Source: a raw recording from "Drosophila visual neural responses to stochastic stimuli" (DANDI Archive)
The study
The authors altered ion channel expression in single cell types of the fruit fly motion-detection circuit to ask how the timing of inputs sets the speed tuning of motion detection. Direction-selective T4 (light edges) and T5 (dark edges) cells compare signals from neighbouring points in space; T4 is excited by Mi1 and Tm3 and inhibited by Mi4 and CT1.

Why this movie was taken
It is one of many recordings and, going by its label (T4T5_GC6f_Mi4), a genetic control: Mi4 driver, no manipulation. Two-photon imaging (930 nm) of the optic lobe of a living female; T4 and T5 carry GCaMP6f, brighter as calcium rises. Left: fluorescence, fixed contrast. Right: dF/F against each pixel's 25th percentile in the clip, black -87.4% to white +680%, dim pixels damped. First 780 of 12762 raw frames, 4 averaged per frame, about 0.31 s apart at the stated 13 Hz (a header says 3 Hz, taken as an error), 0 to 59.69 s. Visual stimuli were used, but their identity and timing here are not stored. Stripes or uniform flicker are probably stray light. Frames appear already motion-corrected; 138 raw frames were moved back, so black margins and jumps can occur. Bleaching uncorrected; scale not recorded; view may be rotated or mirrored.

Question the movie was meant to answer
In this control fly, does T4 and T5 calcium change during the session, and if so where and when?

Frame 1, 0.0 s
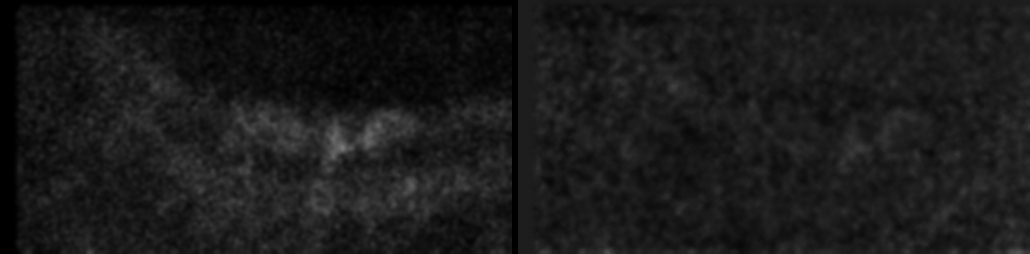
T4 and T5 neurons at rest are holding their calcium low, so GCaMP6f only dimly outlines their processes in this fly's optic lobe. Each T4 cell gathers its inputs on a small dendrite in the medulla, and each T5 cell does so in the lobula; from earlier work, both send axons to one of four lobula plate layers, sorted by preferred direction (PMC5582866). A T4 cell responds to a moving light edge because Mi1 and Tm3 excite it while Mi4 and CT1 inhibit it from offset points in space, with different timing. Depolarization opens voltage-gated calcium channels, and the reporter brightens with the calcium that enters. This fly carries the Mi4 driver without a channel manipulation, so its Mi4 inhibition should be intact, and it supplies the normal reference.

The labelled neuropil forms faint bands beside an unlabelled region, with a few brighter patches along the upper band; these are probably dense clusters of axon terminals or dendrites, though the layer cannot be assigned here. A dim ring below them lies inside the lower band of neuropil and is too faint to be called a cell body. The dF/F is nearly uniform and close to baseline, with only a slight elevation at the bright patches, so no strong response is under way.

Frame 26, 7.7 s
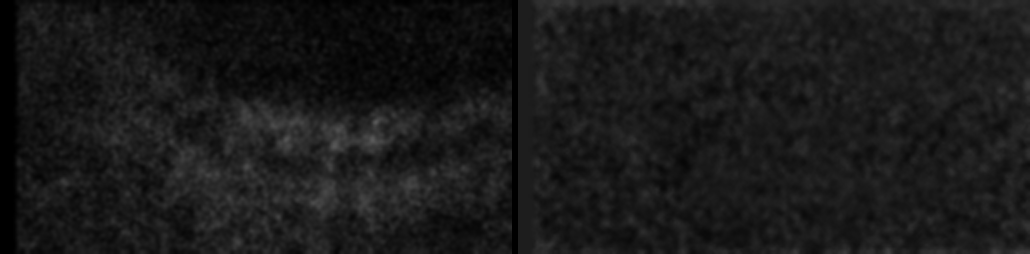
A local group of T4/T5 processes raises its calcium and then clears it, while most of the labelled neuropil stays near baseline. The response fills a short stretch of the oblique arm bordering the unlabelled region, with a weaker patch farther out along the same arm. It is clear at 1.2 s, much weaker by 2.5 s and almost gone by 3.7 s, and the tissue stays quiet through 7.7 s. Because the optic lobe is retinotopic, such a confined response would fit a stimulus crossing a small part of the visual field, or one matching the preferred direction of the cells in that layer. The stimulus is unknown, so spontaneous activity remains possible. The fall probably combines ending input with calcium pumping and buffering, plus the reporter's own decay.

The bright patches at the start also dim by 1.2 s, so they probably held a little raised calcium, perhaps the tail of an earlier response, rather than only dense terminals or dendrites.

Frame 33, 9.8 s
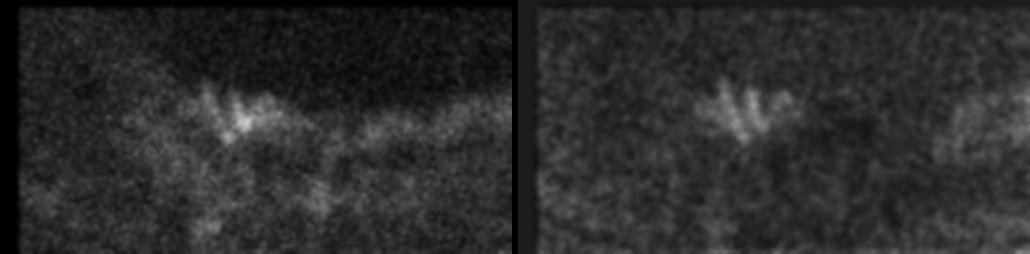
A new group of T4/T5 processes raises its calcium at the inner end of the band, where it meets the oblique arm. The rise is faint at 9.5 s and strong by 9.8 s, so calcium enters within a few tenths of a second, as expected for depolarization opening calcium channels and read out by GCaMP6f. The active elements form a few parallel, finger-like strands crossing the band, probably neighbouring columnar branches or terminals driven together, although their cell identity cannot be assigned.

The far ends of both bands are modestly elevated from 8.9 s, before the strands respond, while the stretch between stays near baseline. Separate retinotopic sites are therefore probably recruited at slightly different times. The tissue also shifts from 8.9 s, so movement may explain part of the far-end rise and the dimmer middle band. It less easily explains the steep brightening of the strands. Unlabelled tissue lifts too, in a smooth climb that about doubles its brightness by 9.8 s; this is probably stray light from a brightening screen, so a moving light edge, which would drive T4, is now a likelier cause than spontaneous activity.

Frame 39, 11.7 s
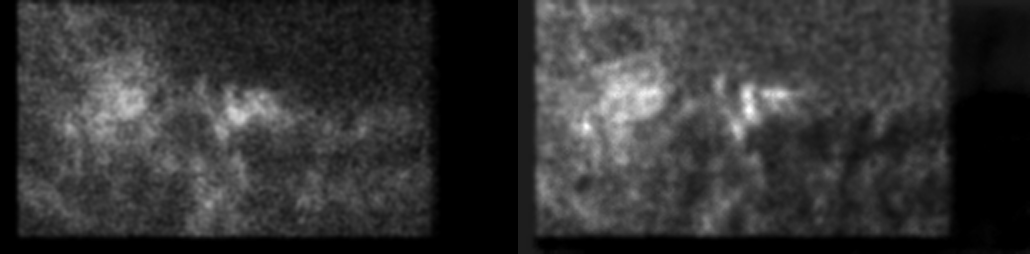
The T4/T5 strands at the inner end of the band reach their peak and begin to clear calcium, while the outer oblique arm starts to respond. The strands' GCaMP6f signal is strongest at about 10.2-10.5 s, when neighbouring strands brighten almost as one cluster, and it falls by about four tenths by 11.1 s. Calcium entry probably weakens as excitation ends or inhibition takes over, while pumps and buffers remove what entered; the reporter's own decay slows the visible fall. The far end of the band returns toward baseline by 10.5 s, so its rise was brief, whether calcium or movement.

In the arm, calcium rises first at the outer corner, faintly from 10.5 s and strongly at 11.4 s, and then in a large patch nearer the junction at 11.7 s as the corner fades. The image jumps at 11.4 s and a wide margin opens, but the two bands hold their place from 11.4 to 11.7 s, so this inward step is probably sequential calcium entry in retinotopic neighbours rather than tissue sliding through the plane. Stray light keeps climbing, as expected if a light edge is crossing the screen. The jump leaves the strands thinner and differently shaped, so their remaining signal is no longer a clean measure of decay.

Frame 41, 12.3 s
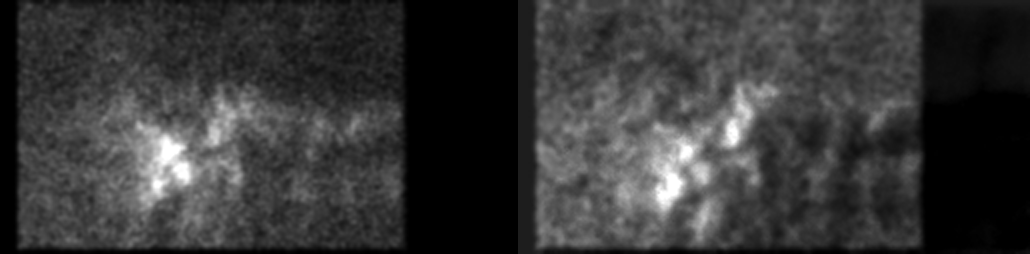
T4/T5 processes nearer the junction of the two arms now carry the strongest GCaMP6f signal, while the large patch beyond the oblique arm goes dim. The patch stretches inward at 12.0 s and is replaced by a compact cluster of bright spots at 12.3 s, probably groups of terminals or dendritic branches. Sequential calcium entry at neighbouring retinotopic sites, as when an edge crosses the visual field, would produce this order.

The margin keeps widening, so the image is still being shifted, but the bands drift only slightly, and away from the junction, while the activity travels several times farther toward it. Tissue sliding through the imaging plane is therefore a poor explanation for the advance, although it may sharpen the loss of the outer patch. The cluster's high brightness also points to truly raised calcium.

The strands by the junction stay bright at their inner end as their outer part fades, so their apparent clearing is incomplete, or the plane now cuts them differently.

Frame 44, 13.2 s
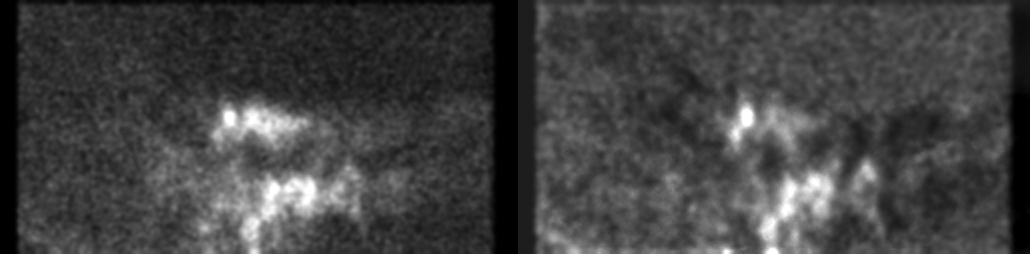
T4/T5 processes farther along the tissue take over the calcium response, which now occupies two roughly parallel bands with a dimmer strip between them. The compact cluster in the oblique arm fades from 12.3 s. Branches nearer the junction brighten at 12.6 s, the signal is weaker and diffuse at 12.9 s, and by 13.2 s a stretch of the lower band is strong, with a separate strand beyond it. A stimulus sweeping across the retinotopic map could recruit neighbouring columns in this order, and the two bands may be different layers or neuropils responding to the same region of visual space.

The margin narrows again, so the image position is still settling and a changing plane remains a minor contributor. The inner end of the upper band holds its place and rebrightens as activity shifts below it, which also favours sequential responses. Farther out, the upper band looks bright but rises only moderately in dF/F, so part of that is its higher resting fluorescence.

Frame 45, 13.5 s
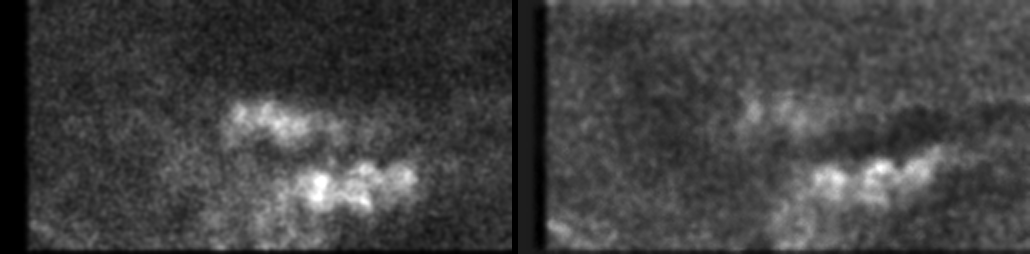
T4/T5 processes farther out along the lower band now carry the strongest GCaMP6f signal, as those nearer the junction fade. At 13.2 s the response centred on the band's inner stretch and a strand running down from it. By 13.5 s that strand is weak, and a chain of bright clumps, probably columnar groups of terminals or branches, reaches past the earlier separate strand. The upper band moves much less, so a simple sideways shift of the whole image does not explain this outward advance. Successive recruitment of retinotopic neighbours would.

Image position still matters: the margins change again, and a strip beside the active chain falls below baseline, as expected if resting neuropil has left its usual position. The upper band's inner spot appears to lose most of its dF/F within 0.3 s, but its fluorescence falls by only about a third. The spot has mostly moved back over its own bright resting place, so calcium there is clearing gradually rather than vanishing.

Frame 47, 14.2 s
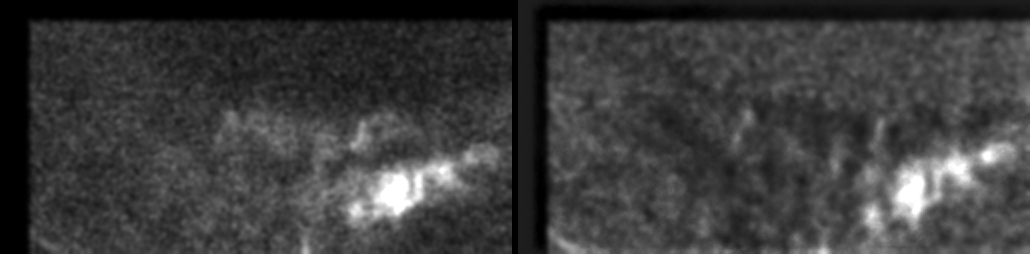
T4/T5 processes ever farther out along the lower band are recruited, while those nearer the junction clear their calcium. The outer clump of the earlier chain becomes an intense cluster by 13.8 s as the inner stretch fades. By 14.2 s the cluster is still bright, the small spot on its inner side is weakening, and two groups beyond it, only faintly raised at 13.8 s, have brightened strongly. This gives the response a rising front and a lingering tail, as expected if an edge drives retinotopic neighbours in turn and GCaMP6f reports each rise faster than its decay.

The image position changes again by 13.8 s, so motion may contribute to that first step. From 13.8 to 14.2 s, however, the margins and the thin strands of the upper band hold nearly still while the front advances. This is the best evidence so far for real sequential calcium entry, though the stimulus is unknown. The upper band meanwhile falls close to baseline, so its activity has ended or its bright processes have left the plane.

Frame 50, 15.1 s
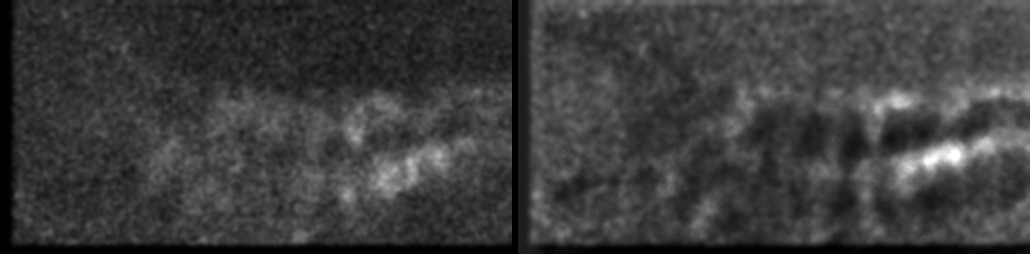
T4/T5 processes along the lower band are now clearing their calcium, and no new group lights up ahead of the front. The large inner cluster, the first of these groups to respond, drops sharply by 14.5 s, while the middle and outermost groups stay bright. By 14.8 s those too are fading, and only a dim chain of clumps remains at 15.1 s. Loss in roughly the order of recruitment, with the tissue nearly in place for the first step, strengthens the case for a wave of real activity. Excitation has probably passed or been cut off by inhibition, leaving pumps and buffers to restore calcium. The wave may continue beyond the field.

From 14.8 s the brain shifts again, so plane changes may hasten the later fall. The upper band's apparent rise is probably not calcium entry: its fluorescence barely changes, and its raised edge is paired with below-baseline strips, as when tissue is displaced against its resting position. That displacement also exaggerates the lower band's remaining dF/F.

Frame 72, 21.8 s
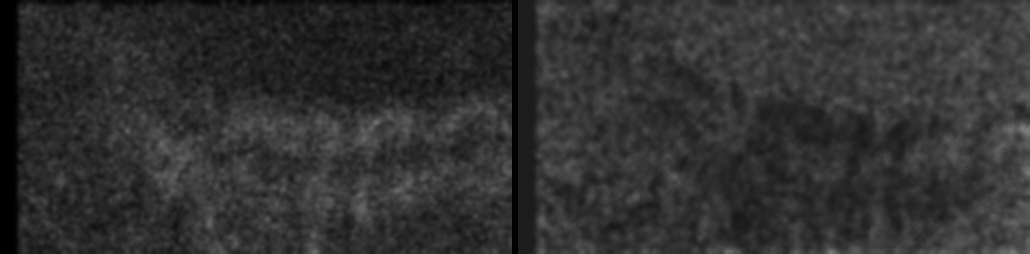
T4 and T5 processes in the lower band finish clearing their calcium, and the labelled tissue returns to rest. The remaining chain of clumps weakens from 15.1 to 17.8 s, is slightly brighter again at 18.2-18.5 s, and is close to baseline by 19.7 s, staying there through 21.8 s. Stray light stays high and steady until about 20 s, so the screen is probably still bright; calcium falls all the same, as expected of cells that answer moving edges rather than constant light.

The 18.5 s rebound is probably mostly displacement: the tissue returns toward its 15.1 and 16.3 s position, and the same paired bright and below-baseline strips reappear. Displacement does not account for the whole tail, because the clumps themselves keep about a fifth of their peak rise in fluorescence at 16.6-18.5 s wherever they lie. Some calcium probably lingers, although a changed depth could add to it, so the tail is not a clean measure of clearance.

In the oblique arm, a small cluster brightens modestly around 18.5-20.3 s and fades from 20.6 s. Its dF/F barely rises, so it is at most a weak local response, or brighter processes passing through the plane.

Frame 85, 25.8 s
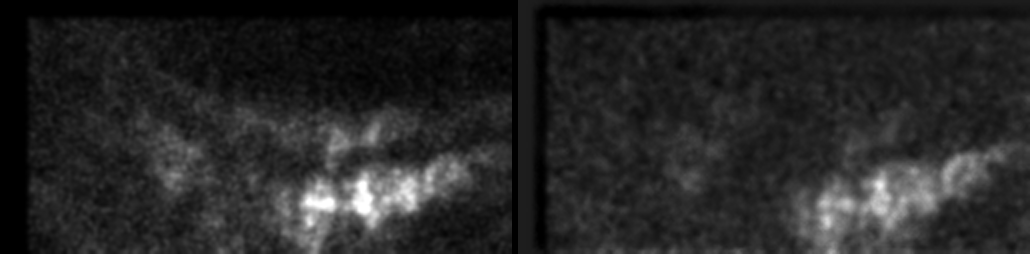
T4/T5 processes respond again after the quiet, and calcium is recruited in much the same order as before: the outer oblique arm, spots nearer the junction, then the lower band. The tissue stays near baseline through 23.4 s. The arm's outer corner rises at 23.7 s, a broad patch of the arm at 24.0 s; this contracts to two compact spots at 24.6 s and gives way to a cluster closer to the junction at 25.2 s. By 25.8 s a long row of lower-band clumps, only weakly raised before, is intensely bright while the arm has mostly faded.

The image again jumps at the start, but the same relay of sites at a similar pace, about 12 s after the first, makes sequential retinotopic drive much the likelier reading. It is probably not the same stimulus: stray light climbed through the first sequence and falls through this one. The first was then probably a light edge answered by T4, and this one a dark edge moving the same way and answered by T5. The repeat is partial: the upper-band strands that preceded the first sequence stay quiet beforehand and rise only modestly.

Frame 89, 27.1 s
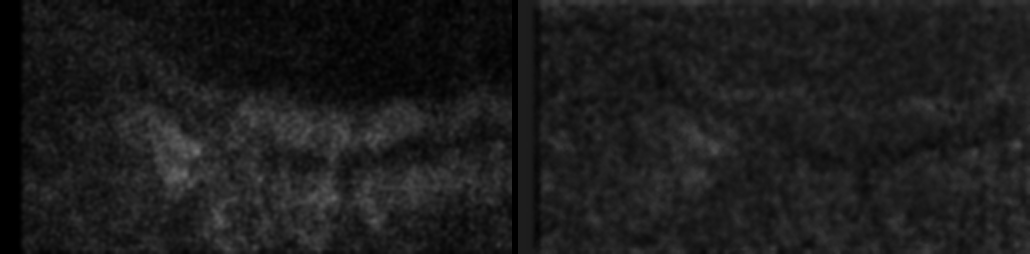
T4/T5 processes in the lower band clear their calcium within about 1.3 s, and the labelled tissue returns close to rest. The inner clumps, nearest the junction, lose most of their GCaMP6f signal by 26.2 s, while the outer stretch is still bright. That stretch fades through 26.5 s and is nearly level with its surroundings by 27.1 s. The same clumps can be recognised in nearly the same place across the first step, so this inner-to-outer loss probably reflects real clearance following a drive that reached the inner columns first. Pumps and buffers then outpace calcium entry, whether because excitation has passed or because inhibition now dominates. If T5 carried this dark-edge response, that inhibition would come from CT1, T5's only inhibitory columnar input, rather than Mi4 (PMC6338461).

The tissue is displaced at 26.5 s, so the paired raised and below-baseline strips there exaggerate the residue. Once it settles almost none remains, so this response clears more completely than the first sequence did. The oblique arm keeps only a weak rise, while the upper band returns to baseline.

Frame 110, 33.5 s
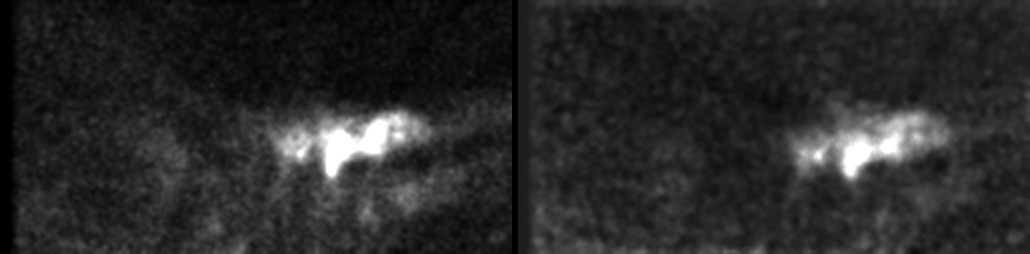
T4/T5 processes in the upper band respond after about five seconds of rest, and this time activity moves inward, toward the junction. The tissue stays near baseline through 30.2 s, and the thin raised strips at 31.4 s mostly reflect displacement. By 32.6 s calcium is raised at the band's far end, with a weaker rise in the lower band there. By 33.5 s the far end has largely cleared, while a middle stretch is intensely bright and sends a tapering process into the dim strip below.

The image shifts again, but the band keeps its place, so real calcium entry is much likelier than a plane change. The lower band was recruited outward and responds only weakly now, so the two bands may be layers preferring opposite directions, driven by an edge moving the other way. Stray light is beginning to climb again, which suggests a light edge and therefore T4, but the stimulus record needed to confirm its direction is missing.

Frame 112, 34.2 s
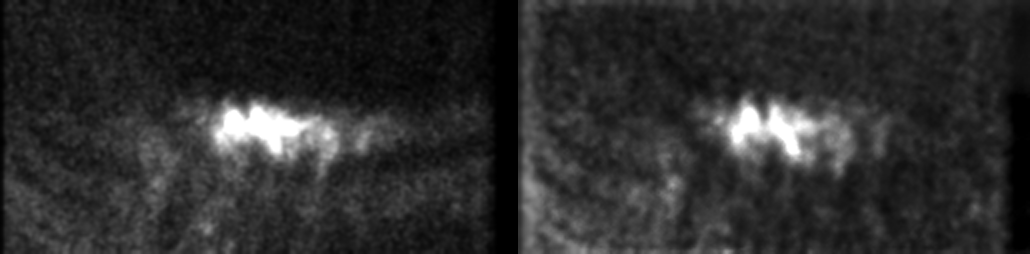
T4/T5 processes nearer the junction take over the upper-band response, while those farther out clear their calcium. At 33.5 s the strongest GCaMP6f signal is in the middle stretch. By 33.8 s it has spread inward over a row of neighbouring clumps, and by 34.2 s two intense groups with finger-like branches lie farther inward. The outer stretch has fallen to a dim residue, with a weaker strand hanging near where the tapering process was, perhaps the same one as it decays. Excitation probably passes from column to column faster than calcium and the reporter can decay, leaving that trail.

The image is shifting: the 33.8 s clumps are smeared together and the margins shift the same way as the activity. The advance is several times larger than that margin shift, however, and its two ends change oppositely, which favours real sequential recruitment. The lower band's weak signal fades, so this inward wave remains largely confined to the upper band, consistent with opposite direction preferences but not proof of them.

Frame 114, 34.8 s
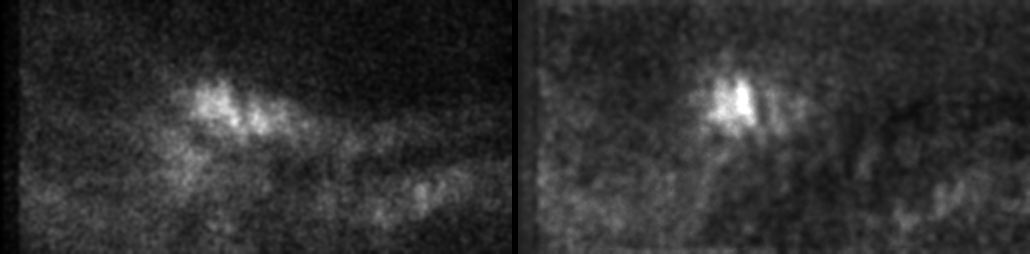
T4/T5 processes in the upper band are clearing their calcium from the outside in, and the innermost group, nearest the junction, keeps the strongest signal. The outer group is down to little by 34.5 s, whereas the inner group is blurred but still as bright in fluorescence as at 34.2 s. By 34.8 s the inner finger-like strands have lost about four tenths of their rise yet stay high in dF/F. This fits an inward wave reaching the end of the band, with the last-recruited columns still holding calcium as pumps and buffers restore the earlier ones.

The image shifts and blurs here, so a changing plane may contribute, but the fall is no faster than the clearance of the lower band at 25.8-26.5 s and does not require it. The two groups are also closer in fluorescence than in dF/F, so a different resting baseline exaggerates their contrast. Any further inward advance is small and no longer clearly exceeds this motion.

The outer lower band reappears with a modest rise that stays with the same clumps as the image moves one way and then the other, so a weak calcium rise is possible as well as displaced neuropil.

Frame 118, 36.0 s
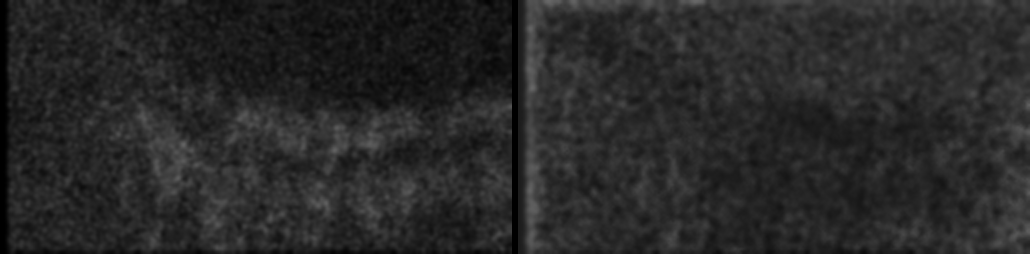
T4/T5 processes finish the inward wave and clear their calcium, with a last, weaker response that passes the junction into the oblique arm. The intense inner strands of 34.8 s collapse by 35.1 s, when a broad stretch of the arm is moderately raised. By 35.4 s only its outer end remains so, and by 35.7 s the tissue is near baseline, where it stays at 36.0 s. This reverses the earlier order, in which the outer arm led, and so fits an edge crossing the map the other way. I therefore probably placed the end of the wave too early, at the inner end of the upper band.

The image jumps before 35.1 s and again by 35.7 s, so displacement may create part of the arm's rise and hasten both losses. Between 35.1 and 35.4 s the margin moves little, making the inner fading likelier to be real clearance. The outer lower-band clumps stay modestly raised until the position resets at 35.7 s, so displacement, a weak calcium rise, or both could explain them.

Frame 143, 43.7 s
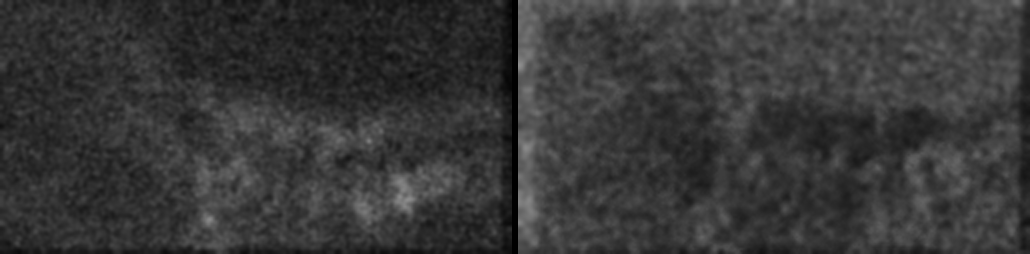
T4 and T5 neurons carry no travelling wave over these eight seconds, but small groups of their processes respond in brief, alternating bursts. Outer lower-band clumps brighten at 38.5 s, 40.6-40.9 s, 42.2-42.5 s and again at 43.4-43.7 s. Between those times a single clump farther in flares instead, at 39.7, 41.5-41.8 and 42.8-43.1 s, and at 39.7 and 42.8-43.1 s two upper-band spots linked to it by a thin strand brighten as well. The strongest bursts exceed three times resting fluorescence and last about half a second, so calcium probably enters a few columns at a time rather than sweeping across neighbours.

The tissue lies almost in its resting place when the inner clump flares, so sideways displacement does not explain it, though it may add to the 42.2 s burst. Small movements in depth, bringing in one set of processes and then the other, remain an alternative. Their cause is unknown.

The inner end of the upper band is also modestly raised at 40.0-40.9 s and fades by 41.2 s. The lift that includes unlabelled tissue is probably stray light; it is high and steady from about 38 s, so no edge is likely to be crossing the screen, which fits the lack of a wave.

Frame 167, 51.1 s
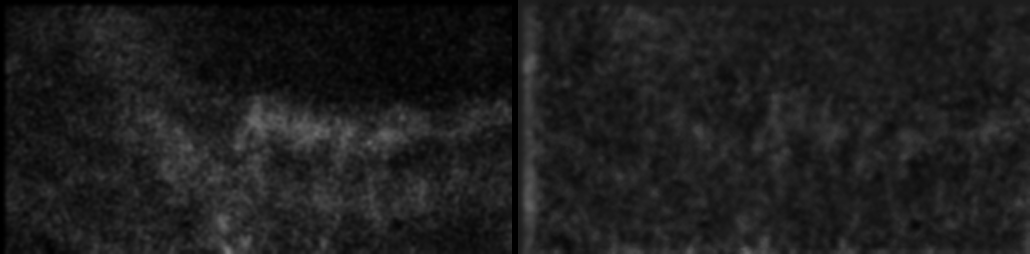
T4/T5 processes in the upper band carry another inward response after the quiet; it again reaches the oblique arm, which then brightens a second time. At 44.9 s calcium is sharply raised only at the band's far end. The middle stretch is bright at 45.5-46.2 s, the inner stretch at 46.5 s, and by 47.4 s these are dim while two spots in the outer arm are intense. The lower band stays weak throughout. The same sites responded in this order from 32.6 to 35.4 s, at a similar pace, although the middle stretch now rises no more than a third as high. Stray light climbed then and falls now, so this is probably T5 answering a dark edge that moves the way the light edge did. T4 and T5 of one preferred direction share a lobula plate layer (PMC5582866), which would explain the shared band.

The image shifts widely at 47.1-47.4 s, so plane changes may alter the amplitudes, but they less easily explain peaks at successive sites in the same order.

The arm is nearly at baseline at 48.0 s, then brightens again along its length from 48.6 to 49.8 s, with spots at and below the junction, before settling by 51.1 s. No travelling order is clear in this second rise, so a late part of the stimulus or a change of depth could explain it.

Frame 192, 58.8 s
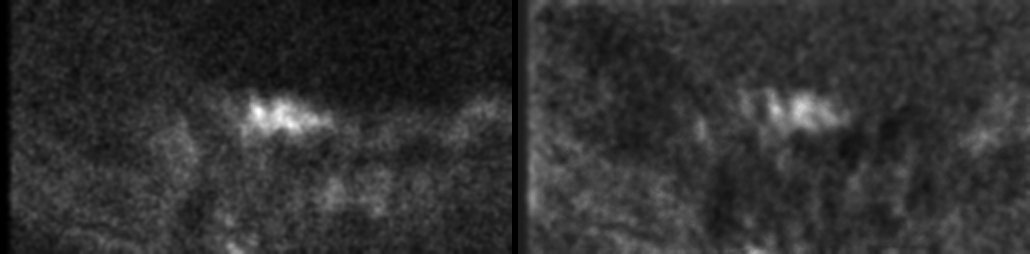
T4/T5 processes at the inner end of the upper band respond strongly after more than six seconds of near rest. Through 57.5 s the tissue stays near baseline, apart from a faint, transient rise around 54.8 s in outer clumps of the lower band, too weak to call a wave. By 58.8 s a tight row of inner clumps is intensely bright, probably neighbouring columns admitting calcium together.

The far end of the band is modestly raised while the stretch between stays at baseline, much as at 9.8-10.5 s. Because that middle stretch was strongly recruited in both inward waves and is silent now, this does not look like a third one. It resembles instead the strands that opened the first sequence about 49 s earlier, and the lower band again responds little so far.

The tissue has also shifted, so displacement may explain the far-end rise and the dark strips. It less easily explains fluorescence this far above rest. Unlabelled tissue is climbing in brightness as it did then, probably stray light from the screen, so a light edge repeating the first stimulus is the likeliest cause.

